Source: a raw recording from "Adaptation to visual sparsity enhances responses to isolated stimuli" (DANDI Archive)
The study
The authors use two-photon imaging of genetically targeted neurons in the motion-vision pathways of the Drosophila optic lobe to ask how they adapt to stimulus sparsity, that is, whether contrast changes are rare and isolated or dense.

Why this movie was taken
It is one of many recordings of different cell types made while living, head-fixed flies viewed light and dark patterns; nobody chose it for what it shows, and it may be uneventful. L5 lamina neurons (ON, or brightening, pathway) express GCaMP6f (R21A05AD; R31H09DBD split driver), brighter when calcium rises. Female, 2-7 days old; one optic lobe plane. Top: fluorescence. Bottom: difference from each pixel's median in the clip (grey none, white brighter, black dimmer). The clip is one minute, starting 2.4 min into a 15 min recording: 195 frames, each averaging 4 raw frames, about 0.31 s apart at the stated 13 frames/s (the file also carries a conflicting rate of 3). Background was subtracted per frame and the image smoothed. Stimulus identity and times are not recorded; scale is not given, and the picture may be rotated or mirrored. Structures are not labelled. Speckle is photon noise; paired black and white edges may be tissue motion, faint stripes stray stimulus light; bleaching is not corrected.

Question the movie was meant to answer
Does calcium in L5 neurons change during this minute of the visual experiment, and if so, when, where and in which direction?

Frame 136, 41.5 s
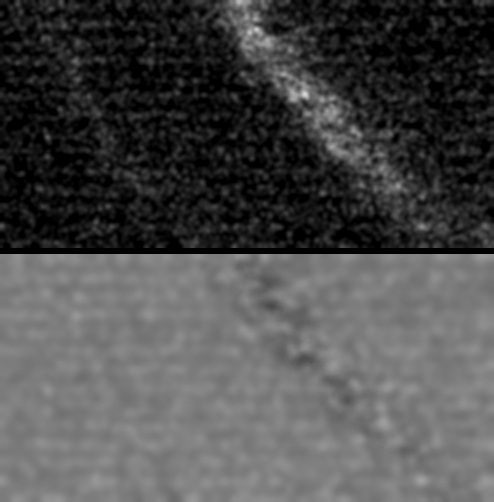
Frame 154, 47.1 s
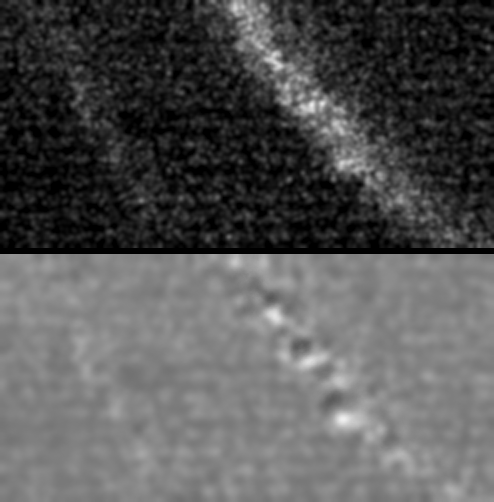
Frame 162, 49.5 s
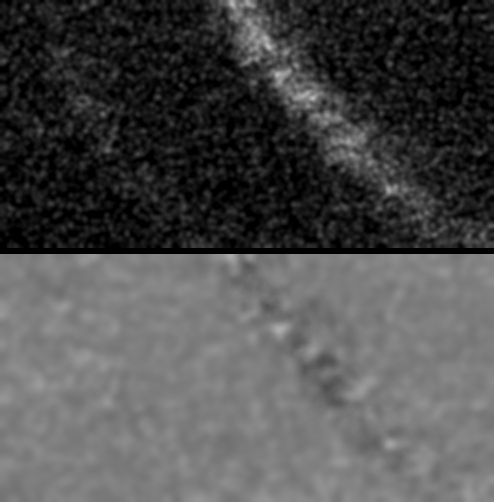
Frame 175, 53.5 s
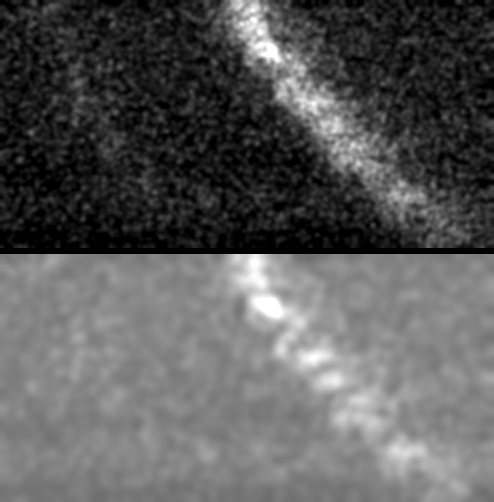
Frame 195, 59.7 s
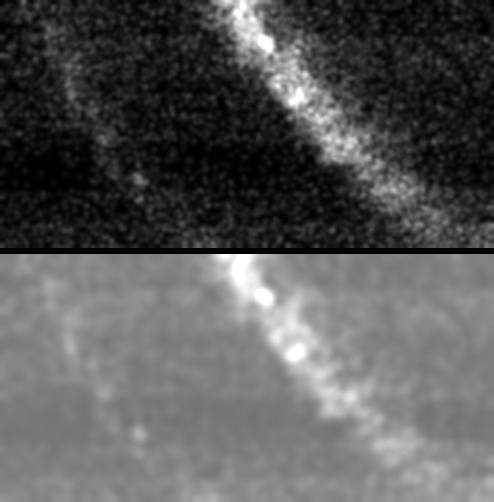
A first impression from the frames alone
L5 calcium switches from brief shared rises to a sustained high state in step with a change in the stray-light pattern. Seen: from 53.2 s the row rises in every stretch and stays about 46 to 92% above its median to the end, against brief rises of 20 to 45% earlier. Fine background stripes give way to broad, changing bands in the same sample. Known: GCaMP6f falls within about a second after a brief entry, so calcium must still be entering or be renewed. Inference: the display probably switched to denser contrast changes, or to a higher mean luminance, and L5 integrates or follows it. This is the clearest link to vision in the clip.

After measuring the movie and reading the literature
Fly L5 neurons stay bright when display changes
At one moment in one fly, when the light leaking from its visual display changed character, calcium in a row of L5 neurons rose to nearly twice its resting level within about a third of a second and stayed high for the 6.5 seconds left in the clip.

The cause of this event could not be tested: no stimulus log, absolute light level or behaviour is available, and the switch happens once, in one fly.

L5 cells feed brightness signals into the fly's ON motion pathway. In this clip their terminals form one bright row and a fainter parallel one. For 53 s the row rests near a floor and gives brief shared rises; then, within two samples, it climbs to nearly twice its floor and remains high to the end, in 7 of 7 usable stretches. Earlier, it never stayed above half the plateau for more than two samples; afterwards it did so for 21, without decay. The clip's end makes 6.5 s a lower bound.

This is unlikely to be optical. The row gained about 97 raw units and its surroundings 15, its width held, and few pixels saturated. A small change in the row's fine pattern came before the step. Averaging four frames could merge separate responses, but the same averaging left the earlier rises brief. Subtracting one background value per frame cannot create the bands, though it hides overall brightness.

The link to the display is good. Fine stripes of about 172-179 Hz, which fit a 180 Hz projector, fell from 82 to 6 % of background power in the same 0.31 s sample as the calcium step. In addition, 17 of 18 earlier brief rises followed a small disturbance of the stray light, unmatched in 162 shifted controls. The converse is weaker: 22 of 35 large disturbances were followed by a rise.

The favoured reading is a change from isolated to dense or stronger contrast. Higher luminance is a serious rival. In two other L5 flies the row followed 7 of 7 bright flashes and then stayed low for about 6 s in dim conditions. Within the plateau, calcium followed the bands only weakly. Integration by L5 is not shown.

One of five other movies, of T4/T5, lost its stripes and rose, but weakly, after upward drift and with imprecise timing. In Mi1 the broad stray light rises while the signal falls, which does not support a general rule. Neither other L5 clip contains the switch.

The source abstract concerns sparse and dense stimuli but does not name L5, and its full text was not reachable. The nearest paper opened, PMC8967382, shows sustained and transient signals in L1-L3. What remains new is one sustained L5 rise at a display switch: probably an ordinary visual response that the stimulus log could settle.

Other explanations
1. Higher mean luminance as main driver: about 27 %, raised after the last test. For: frame background was subtracted, hiding absolute level; in both other L5 movies the row follows bright flashes (7 of 7 each) and then sits low for about 6 s while stray light is low (-0.64 and -0.51). Against: bands alternate throughout; in rec_16123675 most flash responses fall while stray light is still high, which suggests a partly transient response. Both causes may act together.
2. Stray light added to row pixels: under 2 % (about 97 raw units on the row, 15 beside it).
3. Focus or position step: about 3 %. Row width is kept and the pattern change comes earlier. Against my reading, larger frame shifts do occur around and after the switch.
4. Walking or arousal alone: about 4 %, because it would have to start in the same sample; untested as a visually triggered contributor.
5. Slow integration inside L5 (first reader): not separable from unresolved brief responses blurred by the indicator and by 4-frame averaging; the two-sample rise does not require it.

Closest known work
Nearest opened: PMC8967382 (passages). Same: fly lamina neurons, calcium, sustained versus transient responses; L1 and L3 carry sustained luminance-dependent calcium, L2 is transient. Differs: no L5 data in the passages read, luminance steps and flashes, not stimulus density. Left as new: only that L5 shows a non-decaying raised level over 6.5 s at a display switch, in one fly.
Source abstract (full text unavailable): same cell classes and question; L5 level not mentioned.
PMC10522332 (opened, passages): 180 Hz monochrome projector, 930 nm, 6-13 Hz imaging; explains the stripes, although it says filters prevented stimulus light from leaking into its images. No L5 in the passages read.
PMC13211874 (opened, passages): C2 and C3 feedback contacts L5; no L5 recording in those passages.
PMC7485980 (opened, passages): L5 may express 5-HT7, a possible state input; no L5 imaging in those passages.
PMC11450186 (not opened): luminance gain control in transmedullary neurons.

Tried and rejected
Rejected: saturation, widening, additive light, focus step at 53 s. A plateau versus low-state pattern difference (r 0.72) first suggested a plane change; splitting the clip put it before the step. The one-sample lead was noticed after the fact, so it was retested with the best of 8 lags and 4 thresholds and in two background areas. Its sign was inconsistent: bright excursion in one area, dark in the other, so light and dark events cannot be told apart. Event-locked mean background at onset was set aside as possible scatter from the row.
Weak or negative: band strength versus row in the plateau (r 0.38). Mi1 drops at 41.8 s with a stray-light change at 42.2 s, but has no 180 Hz stripes, and its broad component rises while the signal falls, opposite to L5 here. Tm2 rises in the first 4 s without stripes and falls as they start, confounded by recording onset.
Raw-data handling: 4-frame averaging could smooth separate responses into a plateau, but the same averaging left the earlier rises brief. Subtracting one value per frame cannot make bands within a frame, though it hides mean luminance and can shift the row by a few units. The clip's end cuts the plateau, so duration is a lower bound. Contrast is fixed for the whole clip.

